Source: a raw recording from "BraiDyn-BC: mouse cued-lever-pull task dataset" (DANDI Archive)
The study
25 mice were imaged over 15 sessions while learning to pull a lever with the right forelimb within 1 s of a tone and hold it for water. The collection links cortex-wide activity to movement and learning; rest and anaesthetised sensory sessions were also recorded.

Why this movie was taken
It is an unselected excerpt of training day 8 (114 of 209 trials rewarded), so it may be uneventful. Awake, head-fixed male VGluT1-Cre::Ai162 mouse VG1-GC#60, 120 days old; GCaMP6s in excitatory neurons reports population calcium, not single cells, through intact skull. Olfactory bulbs top, visual cortex bottom, left hemisphere left. Left panel: blue-excited fluorescence, fixed contrast. Right panel: blue minus violet dF/F against each pixel's 25th percentile, -4.7% (black) to +22.1% (white); some blood-flow signal remains on vessels. Nine raw frames are averaged per frame (about 0.3 s); 199 frames, 0 to 59.4 s; scale not recorded. Tones (0.2 s): rewarded pull 21.7, 32.3, 43.9, 51.3 s; too short a pull 9.4, 15.4, 59.0 s; missed 3.9 s. Water: 22.2, 32.8, 44.5, 52.3 s. Main lever pulls begin near 10.3, 15.6, 22.0 (repeated to 27.3), 32.6, 38.2 (no tone), 44.3, 52.1, 59.2 s; licking accompanies most.

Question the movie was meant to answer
Does cortical activity change around tones, pulls, licking and water, and if so where and when?

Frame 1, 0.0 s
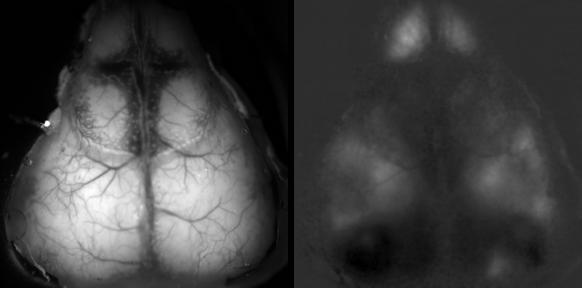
The dorsal cortex and olfactory bulbs of an awake mouse lie beneath intact skull here, and excitatory neurons expressing GCaMP6s brighten as calcium enters during spiking. Each pixel pools many cell bodies, dendrites and axons, and the indicator outlasts the spikes by hundreds of milliseconds, so the movie tracks regional activity. In other work, a tone reaches auditory cortex through the thalamus, while frontal motor areas drive forelimb and tongue through brainstem and spinal cord, and somatosensory areas receive the resulting feedback. The experiment asks how tones, right-forelimb pulls, licking and water engage these areas; forelimb control and touch are mainly crossed, so pulling might favour the left hemisphere.

The clip opens mid-session, nearly four seconds before its first tone, with the cortex already active. Both olfactory bulbs are well above baseline, probably from sniffing or odour input. Paired, moderately raised patches occupy mid-lateral cortex, likely somatosensory. The load sensor registers little body movement here, so they may be spontaneous activity linked across the callosum, whisker movement, or the fading tail of something the mouse did before the clip began. Frontal motor cortex sits near baseline, and most of visual cortex lies below it, except for a small raised patch at the back of the right hemisphere. Because baseline is the 25th percentile, the dark zone means relatively low signal rather than silence, and residual blood-flow signal may contribute.

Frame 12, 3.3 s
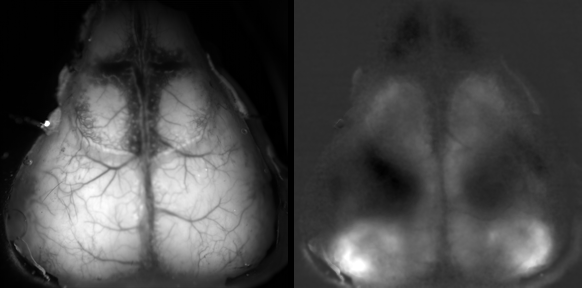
Before any tone, the cortex runs through a large spontaneous fluctuation, with its regions changing partly in opposition. Somatosensory activity and the olfactory bulb signal both fall within about a second, while visual cortex rises briefly on both sides. By 1.8 to 2.1 s most of the dorsal cortex is below baseline, a shared lull in excitatory firing that probably reflects quiet wakefulness, although imperfect blood-flow correction could deepen it.

Recovery starts in paired anterolateral frontal areas and faintly along the midline by 2.7 s. Visual cortex follows on both sides by 3.3 s and becomes the strongest region, while somatosensory cortex stays low. This order suggests a change in arousal or an unrecorded movement such as whisking, with recurrent and callosal connections helping to keep the hemispheres together. Because the first tone comes at 3.9 s, neither the frontal nor the visual rise can be a response to it, and any tone response will ride on this changing background.

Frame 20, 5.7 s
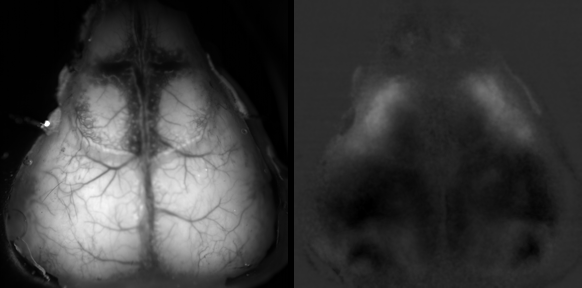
The missed tone at 3.9 s falls within an ongoing cortical fluctuation, and no clear tone response stands out. Visual activity collapses on both sides between 3.6 and 4.2 s, too fast for slow blood flow alone, while somatosensory cortex recovers. Paired parietal patches, probably somatosensory, persist to 4.8 s, with an extra lateral patch on the right. That side was already rising faintly at 3.6 s, so the tone may have added to this activity but did not clearly start it; auditory cortex lies mostly at or beyond the lateral edge of view.

Those patches fade by 5.4 s as paired anterolateral frontal bands brighten and strengthen by 5.7 s. They lie close to the tongue-jaw motor area mapped in other mice (PMC6859494). Visual cortex rises only briefly around a low centre, and most other cortex drops below baseline. The frontal rise comes about 1.5 s after the tone, past the response window, with no recorded pull or lick contact and little body movement, so it cannot be explained by licking at the spout; a jaw movement that missed the sensor, or spontaneous activity, could produce it. Its near symmetry gives no sign of right-forelimb control.

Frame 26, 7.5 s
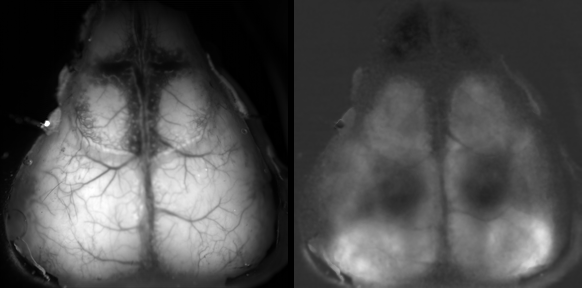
Between trials, the cortex returns to a visual-high, somatosensory-low state like that at 3.3 s, again without a tone or listed pull. Visual cortex gets there in two steps: it rises on both sides by 6.0 to 6.3 s, mainly around a weaker core, dips at 6.6 s as the anterolateral frontal bands rebound, then recovers, left slightly first, to become the strongest region at 7.5 s. This brief opposition, probably set by changing arousal or unrecorded face movement, argues against one uniform rise across the cortex.

Frontal activity then spreads medially and weakens by 6.9 to 7.2 s, so it now involves broader motor cortex rather than mainly the likely orofacial bands. A midline strip, probably medial motor and retrosplenial cortex, also strengthens. Lateral somatosensory cortex recovers by 7.5 s, leaving paired, more medial low patches, perhaps trunk or hindlimb areas, while the olfactory bulbs fall. With the next tone almost 2 s away, this is background activity; its bilateral pattern shows no forelimb-specific preparation.

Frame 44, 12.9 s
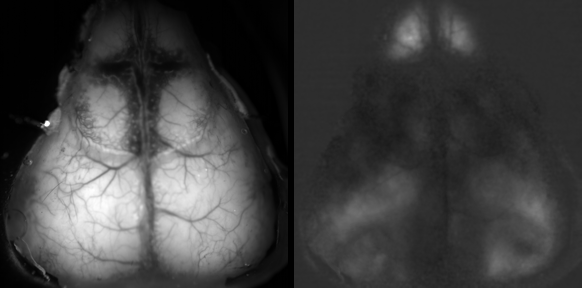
The cortex switches from its visual-dominated resting state to broad bilateral activation around the 9.4 s tone and the short, unrewarded pull near 10.3 s. At about tone onset, visual cortex is still strongest and somatosensory cortex low. Lateral somatosensory and frontal areas begin to rise on both sides by 9.9 s, about half a second after the tone and shortly before the first lick contact and the pull, and are clearly up by 10.2 s. GCaMP6s lags spiking, so this firing began before the recorded movements, reflecting the tone, arousal, preparation or unrecorded early movement.

Somatosensory cortex peaks at 10.8 to 11.1 s, including the formerly low medial parietal patches, consistent with touch and limb or body feedback. Activation on both sides suggests whole-body movement or licking as well as the right-forelimb pull. Midline veins flash at 10.5 to 10.8 s, so brain motion may add to the peak. Frontal activity then subsides, leaving oblique parietal bands that fade by 12.9 s; visual cortex weakens on the left first, while the right stays high past 11.4 s. The olfactory bulbs rise later and remain high, perhaps through sniffing. No water followed, so reward delivery cannot explain this sequence.

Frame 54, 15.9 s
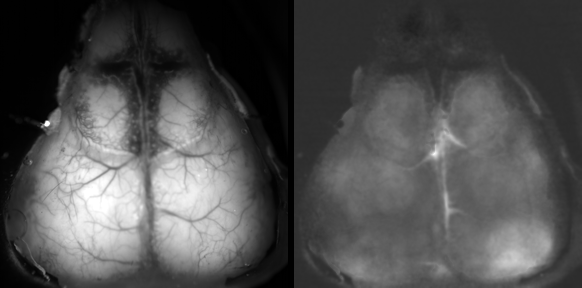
Frontal motor cortex becomes active on both sides well before the 15.4 s tone, so the tone cannot have started it. It rises by 13.5 s as the parietal bands fade, and strengthens through 15.0 s, somewhat more on the right. Paired lateral patches, probably face or whisker somatosensory cortex, join by 14.4 s. No lick contact or pull is recorded until 15.6 s, so this order fits anticipation, face or whisker movement, or a spontaneous fluctuation like the earlier ones. The olfactory bulbs drop from their raised state to below baseline by 14.4 s, perhaps as sniffing changes.

Between 15.3 and 15.9 s, spanning the tone, the short pull and licking from 15.6 s, local contrasts give way to a broad rise. Visual cortex recovers from its low on the left and becomes strongest on the right, while medial frontal activity weakens slightly. This suggests arousal and movement feedback rather than left-sided forelimb control. The sagittal sinus and its veins also brighten abruptly as the tissue around them slips slightly sideways, so brain motion, perhaps with a change in venous blood, may inflate the widespread increase.

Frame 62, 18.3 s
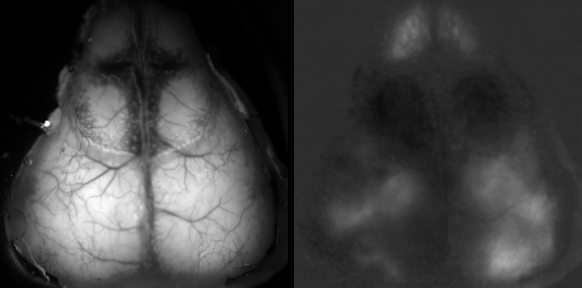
After the short, unrewarded pull, the cortex moves from broad activation to a posterior pattern much like the one after the 10.3 s pull. Parietal activity, probably somatosensory, strengthens on both sides by 16.2 to 16.8 s, then narrows on the left into an oblique band that is weakening by 18.3 s. Frontal motor cortex fades from 16.8 s and falls below baseline by 18.0 s. Lick contacts stop at 16.2 s, whereas the lever is tugged once more at 16.8 s, so the frontal fall may follow the end of licking more than the end of pulling, while body or whisker feedback, or a postural adjustment, outlasts it. The olfactory bulbs switch on by 16.8 s and stay high, again perhaps through sniffing. With no water in either trial, this sequence does not need reward.

Right visual and parietal cortex remain stronger than left, the opposite of the bias expected from a right-forelimb pull. The venous signal disappears by 16.8 s, favouring brief brain motion over slow blood flow; the regional activity that outlasts it is probably neural.

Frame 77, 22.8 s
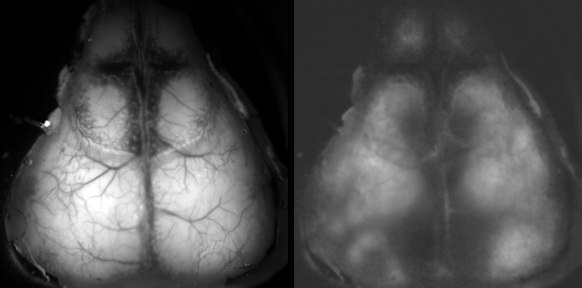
The first rewarded trial recruits most of the dorsal cortex on both sides, after a brief lull. The posterior activity left from the failed pull fades by 19.2 s, and by 19.8 s visual cortex is below baseline. Paired parietal patches, probably somatosensory, recover by 20.4 s and persist at 21.3 s, better on the right, with visual activity ringing a weaker core, so this pattern precedes the 21.7 s tone.

By 22.2 s, just after the tone and the onset of pulling and licking, frontal cortex and the olfactory bulbs have risen too. Cortical activity is much stronger at 22.8 s, in lateral frontal and somatosensory areas, while a medial frontal patch on each side stays low. Water arrives at 22.2 s, so licking, reward and continued pulling overlap. The forelimb-side areas of the left hemisphere are slightly stronger, but the near symmetry favours orofacial or whole-body movement over right-forelimb control alone. The venous signal again suggests brain motion; midline veins fade by 22.8 s as cortex brightens, so the regional rise is probably mostly neural.

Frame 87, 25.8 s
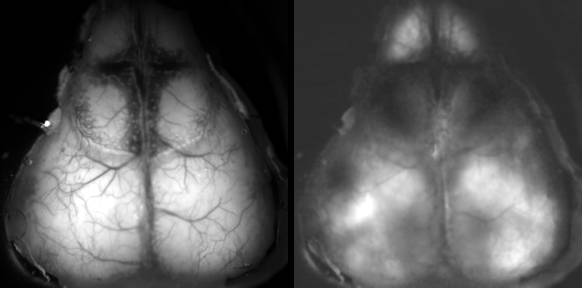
The cortex moves from its reward-period frontal and somatosensory activation into the same posterior pattern that followed the two failed pulls. Frontal activity holds to 23.4 s, fades by 24.3 s, and anterolateral frontal cortex is back at baseline by 25.8 s. Lick contacts stop at 23.5 s, but the mouse keeps pulling, so here the two movements come apart: the anterolateral frontal signal, close to where tongue and jaw motor cortex lies in other mice (PMC6859494), declines with licking rather than with pulling. Meanwhile the olfactory bulbs rise sharply by 24.3 s and stay high. By 24.9 s an oblique parietal band strengthens on the left, beside a lateral low patch that may be face or whisker cortex; right parietal cortex peaks later, near 25.8 s, as visual cortex recovers, more strongly on the right.

Water was delivered this time, so the sequence looks tied to movement or arousal, not reward outcome. Body movement is at its highest of the clip during these repeated pulls, which fits body feedback as the source of the strong parietal signal. Midline vessel signal comes and goes, reaching its strongest of this interval near 24.6 to 24.9 s, so blood flow or brain motion may add to the posterior rise.

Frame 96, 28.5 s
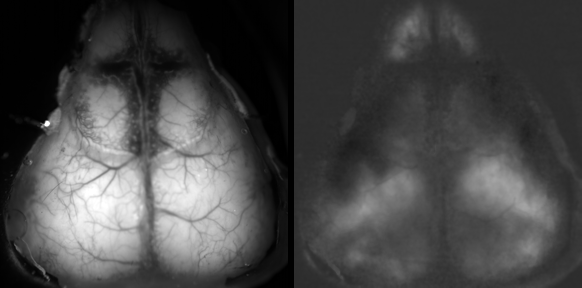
The posterior cortex stays active while the mouse keeps pulling, then begins to quiet within about a second of the last listed pull at 27.3 s. Parietal and right visual activity hold near their peak through 26.7 s, with an intense spot at the lateral end of the left parietal band. Visual cortex weakens first, clearly by 27.6 s; parietal cortex outlasts it but is fading on both sides by 28.2 s, and the olfactory bulbs have dropped by 28.5 s, when parietal cortex is still well above baseline. This timing suggests that body or whisker feedback, or movement-linked arousal, sustains the pattern, with slow GCaMP6s decay stretching its end.

Anterolateral frontal cortex stays at or just below baseline through the later pulls, which come without lick contacts, so these pulls need no strong frontal drive that this signal can show. The left spot lies behind the expected forelimb area, so it is weak evidence for right-limb control. Midline vessel signal vanishes between 27.0 and 27.6 s, as pulling ends, favouring brain motion over slow blood flow; parietal activity survives that loss, so it is probably neural.

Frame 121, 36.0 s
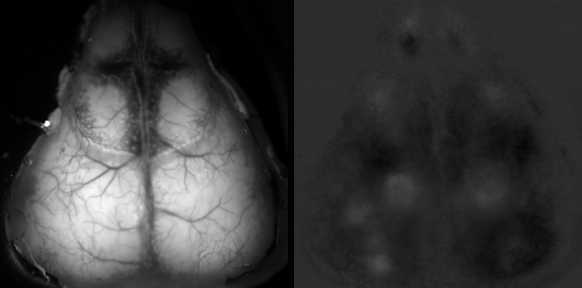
The second rewarded trial repeats the frontal-to-posterior sequence, but ends sooner. The previous response lingers first: parietal cortex and the bulbs are still raised at 29.7 s and the bulbs reach baseline by 30.3 s. Frontal motor cortex is faintly raised on both sides by 30.9 s, before the 32.3 s tone, and stronger at 32.4 s, around tone and pull onset, so preparation or earlier movement probably contributes. Lateral somatosensory cortex, perhaps face or whisker, is then stronger on the right, opposite to the bias expected from the right forelimb.

After water at 32.8 s, somatosensory activity spreads across both hemispheres by 33.6 s and the olfactory bulbs rise, fitting licking, sniffing and body feedback. Frontal cortex subsides by 34.8 s, after lick contacts stop at 33.3 s, while parietal bands persist and visual cortex stays low. By 36.0 s most cortex is below baseline, leaving small paired parietal patches. The mouse adds only one brief further pull near 34.2 s, and body movement stays well below that of the previous trial, so this shorter course supports continued movement or arousal prolonging the previous response.

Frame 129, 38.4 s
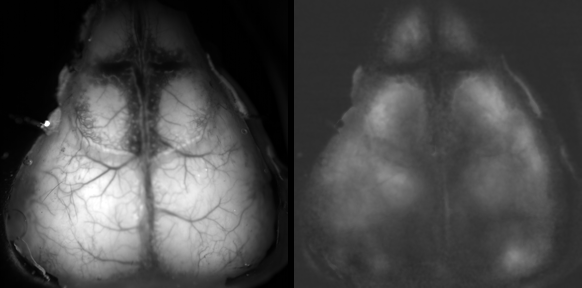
The mouse's uncued pull at 38.2 s recruits much the same bilateral network as the tone trials, so neither tone nor water is needed to evoke it. Anterolateral frontal cortex rises twice beforehand: briefly at 36.3 s, fading by 36.9 s, then more strongly by 37.5 s. The second rise could reflect self-initiated preparation or early face movement; lick contacts begin only with the pull. The first passed without a listed pull, so frontal activity alone does not predict one. At 37.5 to 37.8 s the left hemisphere leads, with frontal activity about a third to a half stronger and a tail reaching back into lateral somatosensory cortex, as preparation of the right limb might produce. Paired midline bands, probably retrosplenial cortex, also rise at 37.5 s while visual cortex drops, most deeply on the left; the visual drop has largely reversed by 38.1 s.

Around the pull, somatosensory cortex and the olfactory bulbs rise quickly, suggesting body feedback and sniffing. By 38.4 s the left parietal patch exceeds the right, although it was already faintly stronger at 36.9 s. Frontal cortex has become nearly symmetrical, and right visual cortex recovers more than left, so at the pull itself the pattern favours movement-linked arousal over forelimb control alone.

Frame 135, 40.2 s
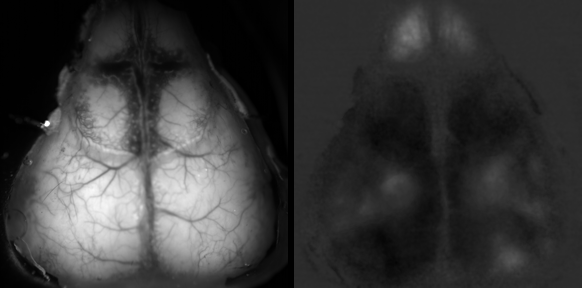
The uncued pull plays out the full frontal-to-posterior sequence and ends within about two seconds, so neither tone nor water is needed for its order or its decay. Frontal motor cortex fades from 38.7 s, reaches baseline near 39.6 s and lies clearly below it on both sides by 40.2 s. Parietal cortex, probably somatosensory, outlasts it: both sides strengthen to about 39.3 s, the left as a sharp oblique band, then shrink to weak medial patches. This lag fits body feedback or postural adjustment following motor drive, with GCaMP6s decay stretching the tail.

The olfactory bulbs stay high as cortex quiets, so they follow a separate input, probably sniffing. The left parietal band is only modestly stronger, and right visual cortex keeps a focus while the left falls low, so forelimb-specific control remains unproven. The deep frontal low probably reflects reduced firing, although imperfect blood-flow correction could exaggerate it.

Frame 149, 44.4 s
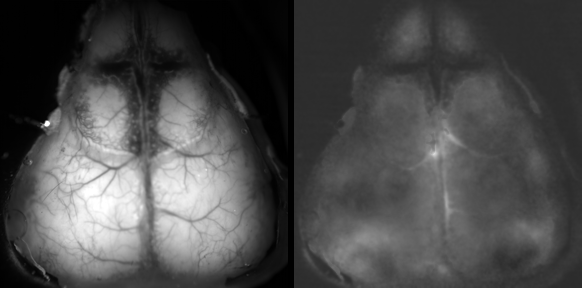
Between trials, the cortex returns to its visual-high, somatosensory-low resting state, then leaves it abruptly around the third rewarded trial. By 40.8 to 41.1 s visual cortex and the anterolateral frontal bands have risen as parietal cortex falls. The left visual core drops far below baseline at 42.3 s while the right stays raised, then both sides are strong by 42.9 s, so the hemispheres can briefly uncouple. The frontal bands vanish by 43.8 s, leaving weak activity beside the midline, probably medial motor cortex. At 44.1 s, between the 43.9 s tone and the start of movement, the whole midline strip, probably including retrosplenial cortex, jumps on both sides. A similar rise preceded the uncued pull, but also occurred near 7.5 s without one, so it is weak evidence for preparation.

By 44.4 s, about half a second after the tone and at the onset of pulling and licking, somatosensory and frontal areas rise on both sides while visual cortex weakens. Water has barely arrived, so reward cannot explain the onset; tone-linked arousal and movement probably do. The midline veins brighten too, so brain motion may inflate this nearly uniform rise, which shows no clear left-forelimb focus.

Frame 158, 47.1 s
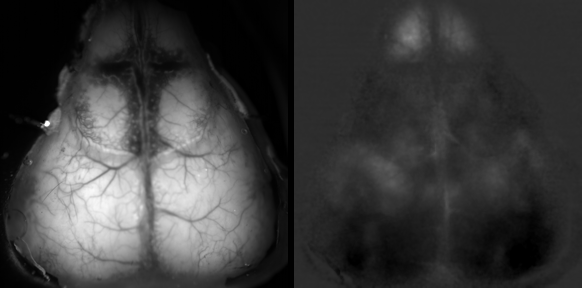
The third rewarded trial narrows from broad activation to somatosensory cortex, then fades along the course seen after the other pulls. Within about half a second of water at 44.5 s, paired parietal patches rise on both sides; they are strongest near 45.6 s and weaken clearly by 46.8 s, consistent with body and limb feedback during pulling and licking, which end at 45.5 to 45.7 s. Frontal cortex stays moderately active to 45.6 s, then subsides by 46.8 s, again before parietal cortex. The olfactory bulbs rise later, from 45.6 s, and stay high, more so on the left, perhaps through sniffing.

Visual cortex keeps only lateral foci at 45.0 s and falls far below baseline on both sides by 47.1 s, deeper than in the second rewarded trial and unlike the pulls that left right visual cortex raised. Visual engagement therefore varies between trials, perhaps with arousal or eye movements; blood-flow residue could deepen this low. The familiar left oblique band does not form this time: the cortex at its lateral end is below baseline by 47.1 s, and the last left activity slants forward and outward toward the expected forelimb and trunk areas, slightly stronger than on the right. Right-limb feedback is possible but unproven.

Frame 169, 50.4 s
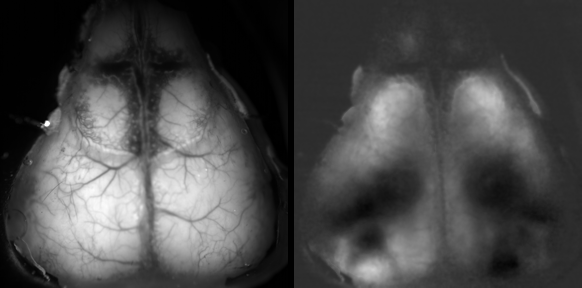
After the third rewarded trial, the cortex falls into a deep lull, then returns to its between-trial state of frontal and visual activity with low somatosensory cortex. Parietal activity has largely gone by 47.7 s, and by 48.3 s somatosensory and visual areas are far below baseline on both sides, while the midline strip, probably retrosplenial and medial motor cortex, stays near or slightly above baseline. The left olfactory bulb fades last, near baseline by 49.2 s, perhaps as sniffing slows.

Recovery begins at 48.6 s in paired anterolateral frontal bands and the left lateral visual margin, then spreads to the midline and broader frontal cortex by 49.8 s. The left hemisphere leads behind the frontal bands: left lateral somatosensory cortex, near the expected forelimb area, is clearly raised at 49.8 s while the right is barely so, and left visual cortex rises around a low core while the right lags. This reverses the earlier right visual bias, arguing against a fixed optical cause. The frontal rise precedes the 51.3 s tone by over two seconds, with no listed pull or lick contact and little body movement, so anticipation, small face or right-limb movements, or spontaneous arousal could drive it.

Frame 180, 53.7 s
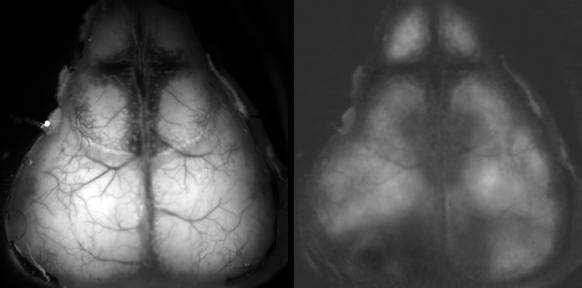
The fourth rewarded trial switches the cortex from its frontal-visual resting state to bilateral somatosensory activity, and the switch starts with licking, before the listed pull. Frontal activity is high at 51.0 s, when right visual cortex also joins the left. Frontal activity is weaker by 51.6 s, just after the 51.3 s tone, while the parietal low begins to fill in. Lick contacts begin at 51.5 s, 0.2 s after the tone and well before the pull at 52.1 s and water at 52.3 s, so orofacial movement and tone-linked arousal can both explain the early change. The midline venous signal, already strong at 51.6 s, fits brain motion from that movement. Lateral somatosensory areas are further raised by 52.2 s.

Medial parietal patches then build to 53.7 s, after the venous signal fades, consistent with body feedback during pulling and licking. The left forms a broad oblique band, but the right has the stronger focus, so there is no clear right-limb bias. Frontal cortex stays moderately active laterally without a new surge at the pull. Left visual cortex falls while right stays raised. The olfactory bulbs dip at 52.5 s and rise sharply by 53.7 s, again late, perhaps through sniffing.

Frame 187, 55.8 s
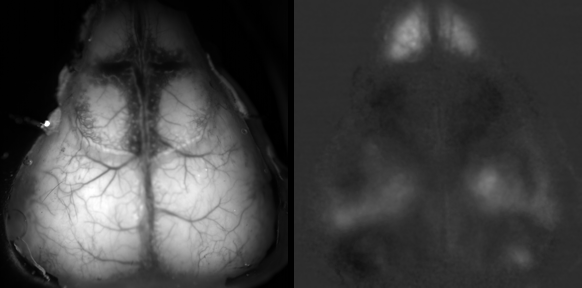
The fourth rewarded trial ends as the earlier ones did: frontal activity shuts down first, while a restricted posterior network and the olfactory bulbs stay active. Parietal activity peaks near 54.0 to 54.3 s on both sides, almost two seconds after water. Frontal and lateral somatosensory areas, already fading, drop further between 54.6 and 55.2 s, when anterolateral frontal cortex falls below baseline. Recorded licking and pulling both stopped at 53.2 s, so this is the tail of a decline that follows movement by more than a second: frontal firing probably eased after licking ended, and slow GCaMP6s decay stretched the fall.

What remains is the left oblique band and a stronger, fixed right parietal focus, probably trunk or posterior parietal cortex responding to posture or body feedback. The band skirts a low lateral patch that lies close to where whisker cortex is found in other mice (PMC6859494), but its outer end reaches the rear edge of that area, so whisker touch is less likely without being excluded. The right-sided focus again argues against right-forelimb feedback as the main driver. Right visual cortex shrinks to a small lateral spot, while the bulbs stay high, probably through sniffing.

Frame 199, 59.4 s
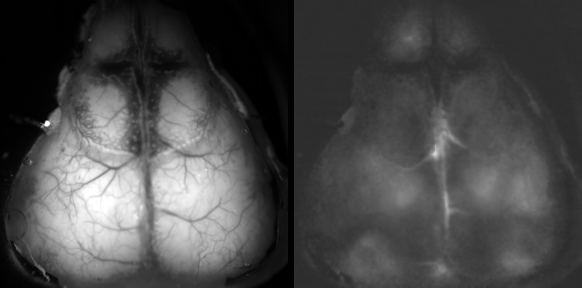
The cortex passes from a lull after the fourth trial into a lopsided resting state, then activates on both sides around the final short pull. Medial parietal activity fades by 57.0 s while visual cortex drops far below baseline. The olfactory bulbs fall below baseline by 57.6 s, perhaps as sniffing slows. A right lateral patch, probably whisker somatosensory cortex, strengthens from 57.0 s and holds to 58.8 s without a left counterpart, so left-sided whisker contact is possible. By 58.8 s visual cortex is raised on the left and low on the right, the hemispheres again uncoupling.

Anterolateral frontal cortex is still low at 58.8 s, so a strong frontal rise need not precede a tone or pull. By 59.4 s, after the 59.0 s tone and with the 59.2 s pull and licking, parietal cortex, frontal cortex and the bulbs have risen. Strong venous signal suggests brain motion inflates this, but the distinct parietal patches are probably neural and show no left-forelimb bias. The movie ends before the decay.

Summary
Excitatory neurons across the mouse's dorsal cortex move between shared states, with GCaMP6s reporting their pooled calcium. Between trials, anterolateral frontal and visual areas often rise while medial somatosensory cortex is low (7.5, 40.8, 49.8 s), broken by lulls (2.1, 48.3 s). Around every main pull, somatosensory areas activate on both sides (10.2–11.1, 15.9, 22.8, 32.4–33.6, 38.4, 44.4, 52.2, 59.4 s). Frontal areas usually rise too, but were already high before the 15.6 and 52.1 s pulls. Frontal activity usually fades first, while parietal bands and the olfactory bulbs persist, as at 28.5 s. Repeated pulling prolonged this sequence after 22 s; short pulling bouts often ended it within a few seconds. Medial parietal activity follows the load sensor closely (r about 0.8 in 2 s bins), whereas anterolateral frontal activity does not (about 0.2). Body feedback and arousal therefore probably sustain the parietal phase, with orofacial drive contributing frontally and slow indicator decay stretching the end. Brief venous signal, as at 15.9 and 59.4 s, comes with a slight sideways slip of the tissue, so brain motion inflates some onsets.

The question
Partly. Cortical activity does change around pulls: bilateral somatosensory areas rise within about half a second of pull onset, sometimes before it, then frontal cortex falls first (22.8–25.8, 38.4–40.2, 53.7–55.8 s). The missed tone at 3.9 s evoked no clear response, whereas the uncued pull at 38.2 s recruited the network without tone or water, so movement or arousal is the better explanation. Failed trials followed a similar course, so no water-specific signal emerged. Licking and pulling mostly overlapped, but lick contacts stopped at 23.5 s while pulling went on to 27.3 s: frontal activity fell to baseline and parietal activity grew. In another session of this mouse, most pulls without lick contacts also raised anterolateral frontal cortex little, though two lick-free pulls in another mouse came with a strong frontal rise. Frontal activity also rose without recorded licks (5.7, 13.5–15.0, 49.8 s), so it is not a simple lick signal. The left forelimb region was slightly stronger at six of eight pulls, but this was partly present beforehand and was not consistent in three other sessions, so no reliable forelimb bias appeared. With few trials, 0.3 s sampling and auditory cortex near the edge, weak tone effects could be missed.

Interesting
1. The olfactory bulbs often rise after cortex, lagging parietal activity by about 0.6 s, and outlast frontal activity, in failed trials (16.8 s) and rewarded ones (45.6, 53.7 s). Movement-linked sniffing could drive this; in awake mice, sniff timing predicts bulb output activity well (PMC3610170). The timing is moderately certain, though it varies; the cause is a guess. Record breathing, and compare trials with odour-free airflow or blocked nostrils.

2. Left and right visual cortex sometimes uncouple: right is higher at 42.3 s, left at 49.8 and 58.8 s. Eye movements, uneven visual input or local state changes could be responsible. In other mice, ongoing activity is less bilateral in monocular visual cortex than elsewhere, even without eye movements (PMC6510533). The reversal makes a fixed optical cause unlikely, but blood-flow residue remains possible. Track both eyes, repeat in darkness, and image a calcium-insensitive fluorophore.

3. Parietal bands outlast frontal activity beside low lateral cortex, probably whisker area (28.5, 55.8 s). They may carry trunk or hindlimb feedback, or posterior parietal postural signals; their outer end touches the rear of the expected whisker area. The pattern recurs in most trials, though not the third rewarded one; its identity is uncertain. Map body areas with touch under anaesthesia, film posture, and briefly silence the band during pulls.

